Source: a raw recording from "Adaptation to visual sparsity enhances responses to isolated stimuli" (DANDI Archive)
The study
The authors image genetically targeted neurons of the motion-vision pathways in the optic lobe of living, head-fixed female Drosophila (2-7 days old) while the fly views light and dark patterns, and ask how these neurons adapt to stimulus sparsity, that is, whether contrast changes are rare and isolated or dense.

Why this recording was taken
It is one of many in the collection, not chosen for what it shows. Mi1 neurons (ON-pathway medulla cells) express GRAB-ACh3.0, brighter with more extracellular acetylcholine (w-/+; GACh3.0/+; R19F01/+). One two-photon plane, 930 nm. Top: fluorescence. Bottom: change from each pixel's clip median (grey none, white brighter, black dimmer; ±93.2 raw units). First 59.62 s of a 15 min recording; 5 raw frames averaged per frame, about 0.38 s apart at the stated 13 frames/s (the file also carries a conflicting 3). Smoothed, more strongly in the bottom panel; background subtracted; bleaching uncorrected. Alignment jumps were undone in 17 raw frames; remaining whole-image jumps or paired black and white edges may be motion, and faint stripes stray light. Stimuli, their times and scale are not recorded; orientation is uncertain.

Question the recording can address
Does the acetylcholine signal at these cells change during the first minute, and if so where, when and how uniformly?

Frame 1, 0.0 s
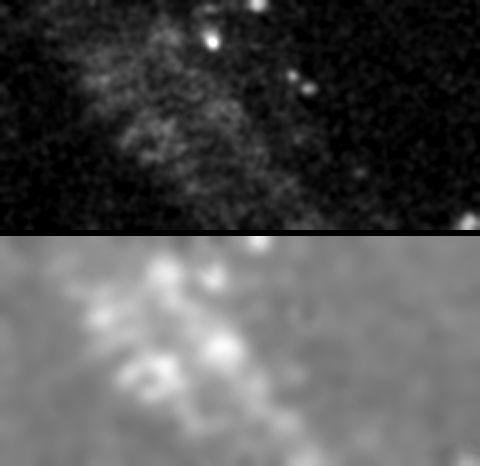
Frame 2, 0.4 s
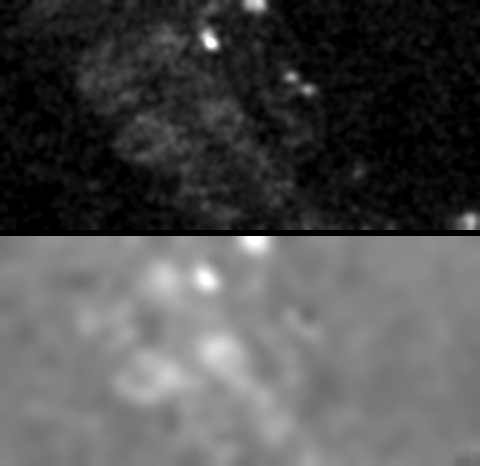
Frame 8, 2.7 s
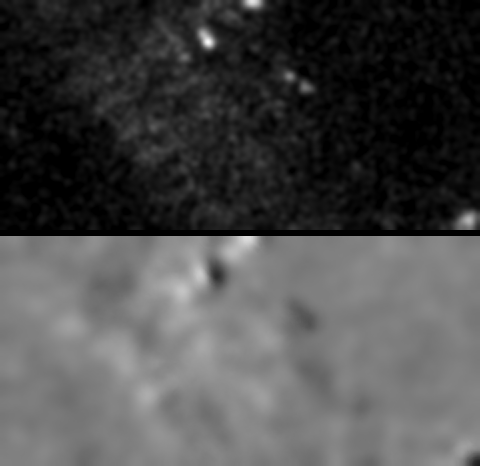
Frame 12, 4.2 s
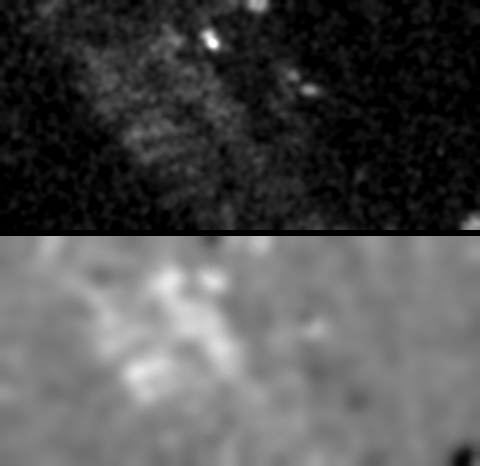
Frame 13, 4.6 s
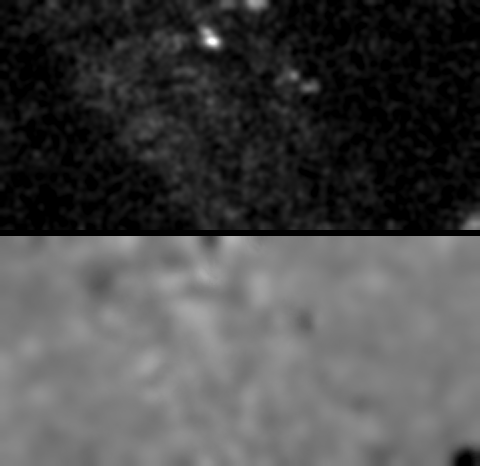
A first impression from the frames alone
The 2 s acetylcholine train may start with the recording, with its second pulse almost missing. The seven clear pulses fall at frames 12, 17, 22, 27, 33, 38 and 43, which fits a fixed period of about 2.0 s sampled every 0.38 s. Extrapolated backwards, that phase predicts pulses near 0.2 s and 2.2 s. The first frame is the brightest of the minute and its patches resemble those at 4.2 s. A small, single-patch rebound occurs at 1.9-2.3 s. The initial excess may therefore be a first pulse on top of early bleaching, followed by a nearly failed second pulse and a recovered third. That order (large, tiny, large, then smaller) is not simple run-down. It could reflect suppression after a strong onset response or a weaker second stimulus.

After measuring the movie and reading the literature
First-second glow probably precedes the flash train
The acetylcholine sensor is brightest as the recording begins, but stray screen light in five of five flies shows a regular train of seven flashes starting only around 4 s, so a nearly failed second pulse at 2.2 s is unlikely.

The Mi1 layer glows most strongly in the first frame and later shows a regular series of acetylcholine pulses. The reader proposed that the glow is the first pulse of that series and that the second, due near 2.2 s, almost failed. No stimulus log, dark recording or raw-rate data were available, so this cannot be settled directly. What can be measured speaks against it.

The later pulses are real: both sensor-bearing strands peak at or within one frame of 12, 17, 22, 27, 33, 38 and 43, while a tissue-free region stays flat. The first frame is 1.61 times the clip median, and most of the excess is gone by frame 3. The rebound near 2 s is small. One patch rises from 60 to 73 raw units (quiet SD 4), and returns to 68-69 at frames 10-11; the trough between is a sideways tissue movement. It looks more like a low plateau than a pulse.

The main evidence is light leaking from the fly's screen. In five of five acetylcholine-sensor flies, pixel noise in the dim part of the field shows seven bursts about 2.0 s apart, from about 3.5-4.2 s to 17 s. It detects 35 of 35 flashes at 5.3 SD or more. At the predicted 0.2 and 2.2 s, the five-fly mean is -0.05 and -0.09 of a flash, with no positive excess. None of the four other sensor flies has a discrete acetylcholine bump at 2.2 s, although one moves too much for a clean fit.

One measurement disagrees. In the main movie the dim-field mean, unlike its noise, is raised at frames 1-2 by 3.2-3.6 SD, about as much as a flash, and by 2.2 SD at frame 6. The four other flies do not show this. I cannot explain it by tissue leak. An unrecorded dark or weak stimulus also remains possible.

The cause of the early excess is untested. All five sensor flies start high, as bleaching or settling predicts. In the main movie its map follows the pulses more than static brightness (beta 0.55 and 0.28), as in one other fly, but two follow static brightness more and the fifth has no usable pulse map. The slower decline in the main movie has the same pulse-like map (0.66), so that pattern does not single out an onset response. In the one calcium fly the Mi1 signal doubles between its first two frames, which a response to scanning or an opening shutter could give.

The source paper's Methods could not be read. The useful outcome is practical: stray light can stand in for a missing stimulus log, and the first second should be treated with caution.

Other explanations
1) Reader's account: first train pulse at 0.2 s, second nearly failing at 2.2 s. FOR: phase extrapolates; frame-1 map resembles pulses (r 0.63); main's dim-field mean is raised at 0-0.4 s and weakly at 1.9 s. AGAINST: no noise burst at either time in 5 of 5 GRAB flies; no discrete bump in 4 of 4 others. Likelihood 5%.
2) Dark or weak stimuli that leave little stray light. FOR: the clock sees brightening only. AGAINST: nothing in 4 of 4 other flies; their frames 6-7 residuals are 0.02 or less. Not excluded. Likelihood 6%.
3) Bleaching or settling as the sole cause of the excess. FOR: 5 of 5 GRAB flies start high; smooth in rec_16123891; in rec_16123846 and rec_16123673 the frame-1 map follows static brightness (beta 0.43, 0.38) more than pulses (0.10, 0.17). AGAINST: in main it follows pulses more (0.55 vs 0.28), as it does in rec_16123891 (0.40 vs -0.01), whereas main's late decline follows static brightness (0.46 vs -0.11). Likelihood 55%.
4) A general, slowly falling acetylcholine level. FOR: main's slower decline (frames 4-5 to 46-60) is also pulse-like (beta 0.66), as in rec_16123846 (0.52), so a pulse-like map does not single out a brief onset response. Frame 1 also resembles later events at 26.9 and 38.8 s (r 0.60, 0.56). Likelihood as a contributor 35%.
5) For the rebound alone: low acetylcholine plateau plus motion at frames 8-9. Likelihood 75%.

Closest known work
Nearest opened: PMC8371135 (passages). Same: two-photon recording of fly medulla neurons with 2 s full-field ON and OFF flashes. Differs: 4 s gaps, calcium in Tm9, no acetylcholine at Mi1, no recording-start transient in the passages read. What is left as new is only the technical observation of a high start before the train.
PMC7515906 (opened at passages): filters against stimulus light bleeding into detectors. Same contaminant; differs, not used for timing in the passages read.
PMC7485980 (opened at passages): first 60 s of slow calcium recordings not shown; that passage gives no reason.
PMC13211874 (opened at passages): GCaMP imaging of motion pathways with grey interleaves; no start transient in the passages read.
PMC8711009 (not opened; search opening only): humans see pulsed infrared by two-photon absorption. A lead for laser-evoked vision, not a test in flies.

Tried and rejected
GCaMP stray light as a clock: fluorescence dominates the background. Neuropil pulses in rec_16123752: too dim and overcorrected by background subtraction (pulse mean -1.63); used for timing only. Fits leaving out frames 1-2: unstable in rec_16123752 (residual -0.68). The bleaching fit also fails in rec_16123846 at frames 3 and 8-9 (-0.09, 0.07, 0.06), where that fly moves 6-10 px, so its "no bump" rests on frames 6-7 only. Compact spots as bleaching reference: spot A saturates, others move. Quiet-pair null for map matches uses smaller signals than frame 1, so it is lenient to a match. Leak correction may overcorrect where the baseline decays: rec_16123846 and rec_16123752 go negative (-0.37, -0.15 at 2.2 s). General run-down of pulses: absent in rec_16123891 and rec_16123673.

